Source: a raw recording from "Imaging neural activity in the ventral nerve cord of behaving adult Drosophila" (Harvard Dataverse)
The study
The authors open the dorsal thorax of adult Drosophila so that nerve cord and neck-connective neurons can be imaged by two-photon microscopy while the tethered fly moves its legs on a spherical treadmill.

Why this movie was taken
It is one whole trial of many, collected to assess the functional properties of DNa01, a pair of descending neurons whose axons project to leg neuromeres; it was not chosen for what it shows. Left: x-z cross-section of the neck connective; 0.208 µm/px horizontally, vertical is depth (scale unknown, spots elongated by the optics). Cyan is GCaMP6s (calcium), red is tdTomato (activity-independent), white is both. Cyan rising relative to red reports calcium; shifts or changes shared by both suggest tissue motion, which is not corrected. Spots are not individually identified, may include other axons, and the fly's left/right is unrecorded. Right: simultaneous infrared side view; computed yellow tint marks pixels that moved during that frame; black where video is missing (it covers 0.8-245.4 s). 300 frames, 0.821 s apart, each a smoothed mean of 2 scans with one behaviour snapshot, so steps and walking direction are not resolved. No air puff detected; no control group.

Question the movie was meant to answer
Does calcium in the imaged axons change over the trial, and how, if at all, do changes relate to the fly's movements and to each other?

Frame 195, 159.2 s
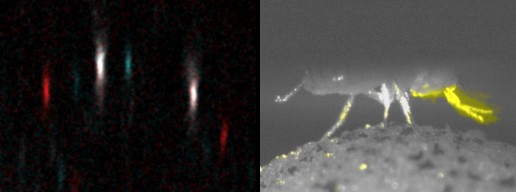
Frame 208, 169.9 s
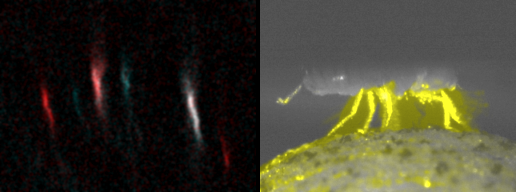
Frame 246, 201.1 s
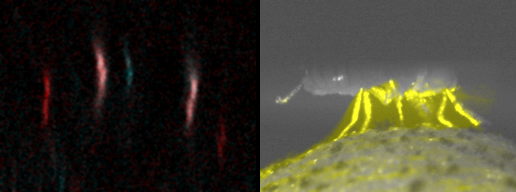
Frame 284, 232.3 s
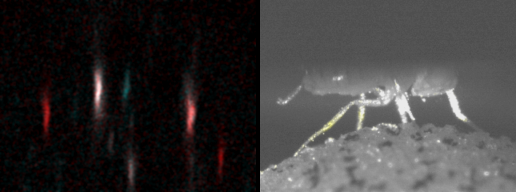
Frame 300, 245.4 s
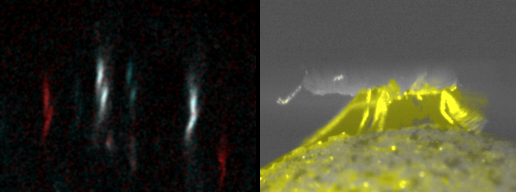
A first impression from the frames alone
The two candidate axons exchange calcium levels within one uninterrupted stepping bout. In the frames, the axon without close GCaMP6s-rich neighbours nears balance at 226.6 s, then falls toward tdTomato by 228.2 s while the fly still steps. Its partner rises to balance over the same seconds, and every displaced copy agrees at 229.1 s. The outer tdTomato-dominated profile keeps its bias, so a channel-wide shift is unlikely. It is established in other recordings that the left-right DNa01 difference tracks rotation (PMC12279373). It is inference that this exchange reflects a change of steering, with one command withdrawn as the other is raised.

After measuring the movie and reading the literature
Two probable walking-command axons trade calcium once
In one of the 28 stepping episodes with opposite changes that we counted, calcium fell in one probable DNa01 axon while it rose in its partner; the change is real, but turning could not be measured and the pattern fits what is already published for these steering neurons.

DNa01 neurons are a left-right pair of descending cells projecting to the leg neuromeres. The first reader saw the two bright profiles exchange calcium while the fly stepped, and read a change of steering. Steering is untested here: the side view gives neither axis nor sign of turning, and the profiles are not individually identified.

The exchange itself is real for this one event. The right axon's GCaMP6s/tdTomato ratio goes 0.56, 0.78, 0.87, 0.71, 0.57, 0.66 over frames 275-280 while the left climbs from 0.52 to 0.98; the outer red profile stays at 0.06-0.08. Pixel error is at most 0.03. Displacement, depth and tdTomato brightness explain about 1% of fast ratio variance, and removing them leaves the swap unchanged. Two-scan averaging doubles the images and blurs timing, and copies differ by up to about 0.14, but averaging cannot make opposite trends over several frames. The excerpt was chosen after the fact.

The wording needs adjusting. The fly had been still; the right axon rose at bout onset and fell, while the left rose more slowly and peaked later. Rough deconvolution shows both driven at 276-277, the left alone at 278-279, both at 280. The right fall is no faster than its fastest falls at rest, so clearance would explain it. These are overlapping, staggered transients, not a demonstrated withdrawal of one command.

Opposite changes above 0.15 log units during stepping occur 28 times: 4 here, 9 in 1614, 15 in 1400 (a second fly), 0 in 1632. In three of four movies that is what shuffling within stepping gives; 1614 is borderline (p 0.045). At 0.25, picked afterwards, this movie shows an excess (2 windows against 0.2, p 0.007) and the other three do not; one episode remains there after motion regression. The event is the second largest of 182 moving windows and the only one above 0.30 in this fly's three trials. So it is unusual in size, but there is no consistent sign of reciprocal coupling, and 2-frame changes correlate at -0.01 to +0.35.

The source paper reports that left and right A1 activities are not highly correlated (r = 0.53) and that single-sided events go with ipsilateral turning. The nearest result, PMC12778575, shows right-left DNa01 calcium scaling linearly with rotation during walking; PMC12279373 shows example dual DNa01 recordings agreeing, with its see-saw model for DNa02. A steering change is therefore a fair inference (about 60%), and little is new. Aligning raw ratios with this trial's ball rotation would decide it.

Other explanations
1. Tissue motion, depth or averaging. For: displaced and doubled images; tdTomato left/right shifts 15% over 277-280; copies differ by up to about 0.14. Against: motion variables explain about 1% of ratio variance, the swap is unchanged after regression, the outer profile is flat, and asymmetry lasts into still frames 281-284. Two-scan averaging and smoothing blur the timing but cannot make opposite trends over several frames. About 4%.
2. Saturation or display scaling. Against: five of six frames unsaturated in both axons. About 1%.
3. Active reciprocal command. For: second largest change in left-right difference of 182 moving windows in the main movie; the small excesses at 0.25 here and at 0.15 in 1614. Against: no excess at 0.25 in the other three movies (p 1.0, 0.64, 0.11), none at 0.15 in three of four, correlations positive or near zero, passive-like decay. About 10%, not exclusive of the best explanation.
4. A profile is not DNa01, or the left one includes its GCaMP6s-rich neighbour. For: spots are unidentified. Against: the mask requires tdTomato, and the neighbour's signal (0.61, 0.93, 0.80, 0.62 at 277-280) does not follow the left axon's steady rise, though that measure is noisy (0.31-0.97 over 273-283) and so inconclusive. About 8%.

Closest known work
PMC12778575 (opened in part), the nearest: DNa01 calcium, right-left difference linear with rotation, analysed within walking with bout edges excluded. Same quantity; differs in having yaw, jGCaMP7s and averages over flies.
PMC6197219 (opened in part): same line and dataset; asymmetric DNa01 calcium tied to ipsilateral turning; event averages, not this crossover.
PMC12279373 (opened in part): two example dual DNa01 recordings (Figure 3 supplement 2) relate rotation to right-left firing difference; the see-saw model is proposed for DNa02, not DNa01, in the passages read.
PMC9605690 (not opened; search listing): descending-neuron population imaging.
Left as new: only a clean single-event example of staggered transients within one bout.

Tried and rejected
- Turning from the side view: ball tint rises at frame 279 (right side 0.95 against 0.42 at 278), but texture orientation stays at 5-6° and gives no axis or sign.
- Circular-shift null mixed rest with stepping and made opposition look rarer than chance; replaced by shuffling within stepping windows. Overlapping windows are treated as exchangeable, so these p values are approximate and uncorrected.
- Outer-profile control in 1400 failed (few tdTomato pixels); no flat-control claim is made there.
- GCaMP6s-rich neighbour as a control: too noisy to decide.
- Three thresholds beyond 0.15 were tried only for counting.

